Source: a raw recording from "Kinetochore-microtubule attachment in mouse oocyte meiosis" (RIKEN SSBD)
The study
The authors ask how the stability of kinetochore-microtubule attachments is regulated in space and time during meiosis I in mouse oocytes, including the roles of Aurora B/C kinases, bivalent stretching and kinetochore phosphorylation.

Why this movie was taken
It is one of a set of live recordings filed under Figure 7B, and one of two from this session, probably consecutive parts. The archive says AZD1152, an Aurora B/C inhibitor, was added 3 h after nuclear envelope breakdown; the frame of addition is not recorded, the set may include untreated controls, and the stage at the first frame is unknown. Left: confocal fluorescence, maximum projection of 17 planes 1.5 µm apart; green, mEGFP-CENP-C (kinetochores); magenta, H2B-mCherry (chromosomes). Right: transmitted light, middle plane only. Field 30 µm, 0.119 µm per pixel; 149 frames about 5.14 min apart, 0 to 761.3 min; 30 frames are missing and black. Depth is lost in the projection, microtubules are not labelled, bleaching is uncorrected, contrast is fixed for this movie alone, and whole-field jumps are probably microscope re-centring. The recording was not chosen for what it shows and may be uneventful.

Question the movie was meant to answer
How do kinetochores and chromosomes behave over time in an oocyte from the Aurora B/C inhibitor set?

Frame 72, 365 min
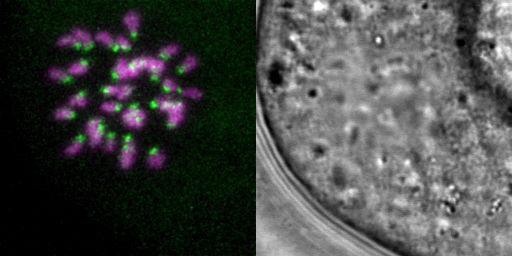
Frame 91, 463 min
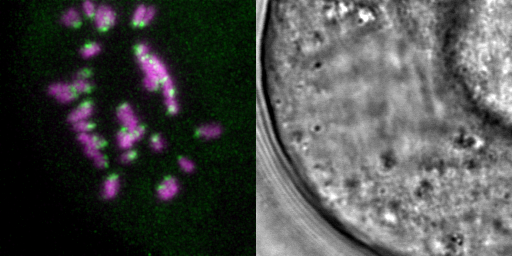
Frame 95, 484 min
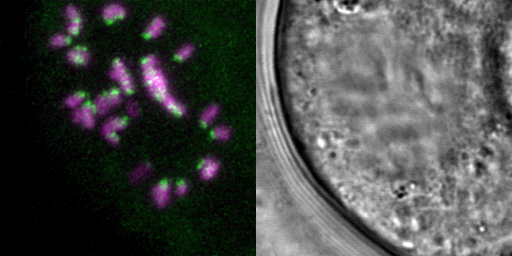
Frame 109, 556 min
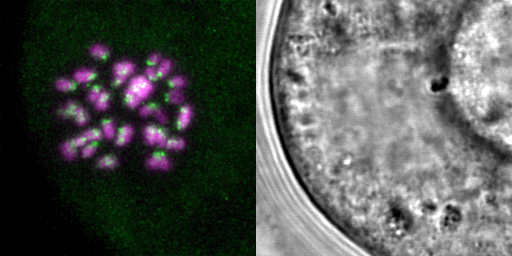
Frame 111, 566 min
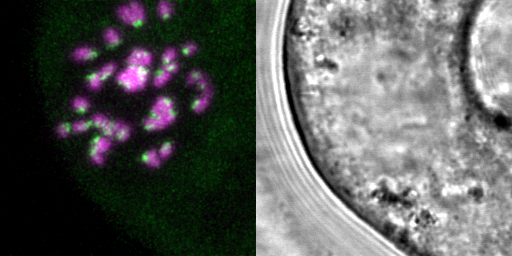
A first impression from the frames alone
One chromatin group can be followed through most of the last 6 h while the chromosomes around it change partners within minutes. Seen: chains, rows and clusters break up within about 5-20 min, yet a dense body can be followed through most frames from 365 to 761 min. It lengthens, shortens and gains or loses neighbours without clearly resolving. Inference: two classes of chromosome may coexist, free univalents that exchange neighbours and a core that stays linked by chiasmata, unresolved arms or chromatin stickiness. Linked chromosomes can be pulled from opposite sides and held centrally, whereas univalents are pushed outward, so linkage itself could sort them. A tight bundle on shared microtubules is the main alternative.

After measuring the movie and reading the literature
A chromosome clump forms late, then lingers
In one mouse egg whose division apparently failed, the densest clump of chromosomes appeared more than two hours later, could be followed for about four hours and less surely for two and a half more; whether its chromosomes are physically joined or just crowded together could not be tested.

What holds the body together was not tested and cannot be tested here: the movie is a projection of one oocyte, microtubules are unlabelled and nothing was cut or depolymerised. The reader's linked core is therefore neither shown nor excluded.

What is seen is a dense body that appears late. A large protrusion forms, two bridged chromosome masses separate and they reunite by about 226 min. This resembles the cytokinesis failure reported for Aurora B/C perturbation (PMC3937256), but drug treatment of this oocyte is unrecorded. The reunited mass is briefly dominant (peak ratio 1.4-1.65 at frames 45-47), then loosens. In 18 of 18 usable frames from 51 to 71 the ratio is 1.27 or less; in 36 of 36 from 73 to 116 it is higher. By eye an arc of distinguishable chromosomes fills in to a bar at 72-77. This disfavours, but does not rule out, a core inherited from the bridge: smaller clumps persist at 51-71, and a sheet turning edge-on could imitate formation.

The body can be followed for about four hours: 0 of 40 steps from frame 72 to 120 fail a lenient 2 µm rule, for which no control group was run. Then 8 of 22 steps fail, and at 117-127 it dominates in only 3 of 9 frames. Continuity to 761 min is plausible by eye, not shown. It loosens to a chain at 86-88 and neighbours join at 96-102.

The surroundings offer an ordinary reason. Isolated objects carry CENP-C at the inward end in 95% of 158 detections at 51-71 and 86% of 396 afterwards; on both sides of the body at 6-9 µm, 47 of 47 and 95% of 57 face inward, but at 3-6 µm only 79% and 83%, and late in the movie 78% overall. I infer mono-oriented chromosomes around a crowded partial plate. Against this, paired kinetochore rows are not resolved, the late body lies to one side, and facing the body cannot be separated from facing the array centre.

Projection matters: axial blur and filled gaps can exaggerate density and contact, and can merge successive clumps. Visible gaps are real, so projection cannot invent the separation at 51-71.

None of 3 other movies repeats it, and none is matched. The nearest opened paper, PMC11442388, already reports aligned and misaligned chromosomes together under AZD1152 in metaphase II. What remains is one time course in one oocyte; the source paper's full text was not available.

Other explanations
1. Chromatin stickiness acquired late, about 0.2. For: smooth, compact outline at 107-116 and 140-149; clumps in L19. Against: loosens to a beaded chain at 86-88. Untested.
2. Serial clumps or projection crowding taken for one body, about 0.15. For: 8 of 22 steps after frame 120 fail the tracking rule; several dense groups coexist; axial blur and filling of gaps in a maximum projection raise the smoothed score. Rotation of a sheet from face-on to edge-on could mimic formation at 72-77. Against: 36 of 36 usable frames at 73-116 have one dominant peak and 0 of 40 steps up to 120 fail, though the rule is lenient and has no control.
3. Core linked by chiasmata or unresolved arms since anaphase, about 0.1. Against: no dominant dense group in 18 of 18 frames at 51-71, and gaps visible in projection are real gaps. For: smaller touching groups persist then, a linked sheet seen face-on could look loose, and single residual bivalents are not excluded.

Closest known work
Nearest: PMC11442388 (opened, passages): AZD1152 in mouse metaphase II makes chromosomes, and especially single chromatids, leave the plate within 2 h, imaged live with CENP-C and H2B. Same: aligned and misaligned chromosomes together. Different: Sycp3 knockout, inhibitor added at metaphase II, no failed first division. What is left as new is only the time course of one dense group in one oocyte after an apparently failed division.
PMC3937256 (opened, passages): dominant-negative AURKC gives cytokinesis failure with retracted polar body and misaligned univalents, like ZM447439 and AZD1152; 100% polyploidy when both kinases are perturbed. Different: passages read describe no persistent dense group.
PMC4507009 (opened, passages): univalents move independently of bivalents in aged mouse meiosis I. Different: no inhibitor, no dense core.
PMC4607871 (opened, passages): review of Aurora B in correcting syntelic and other wrong attachments in mitosis. Different: general mechanism.
PMC2903667 (Aurora-C deficiency and polyploid oocytes): requested, not in the open collection.

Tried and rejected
Largest connected H2B component: rejected, it merges with chains and varies from about 0.2 to 0.6 of chromatin. Peak ratio between movies: not diagnostic. Testing whether free chromosomes point at the body or at the array centre: not separable (0.58 and 0.59). Kinetochore foci inside the body: too crowded to count chromosomes. Partner-exchange time: not measured, because of 5 min sampling and black frames. My earlier argument that a maximum projection excludes crowding was withdrawn, because axial blur and filled gaps raise the smoothed score.

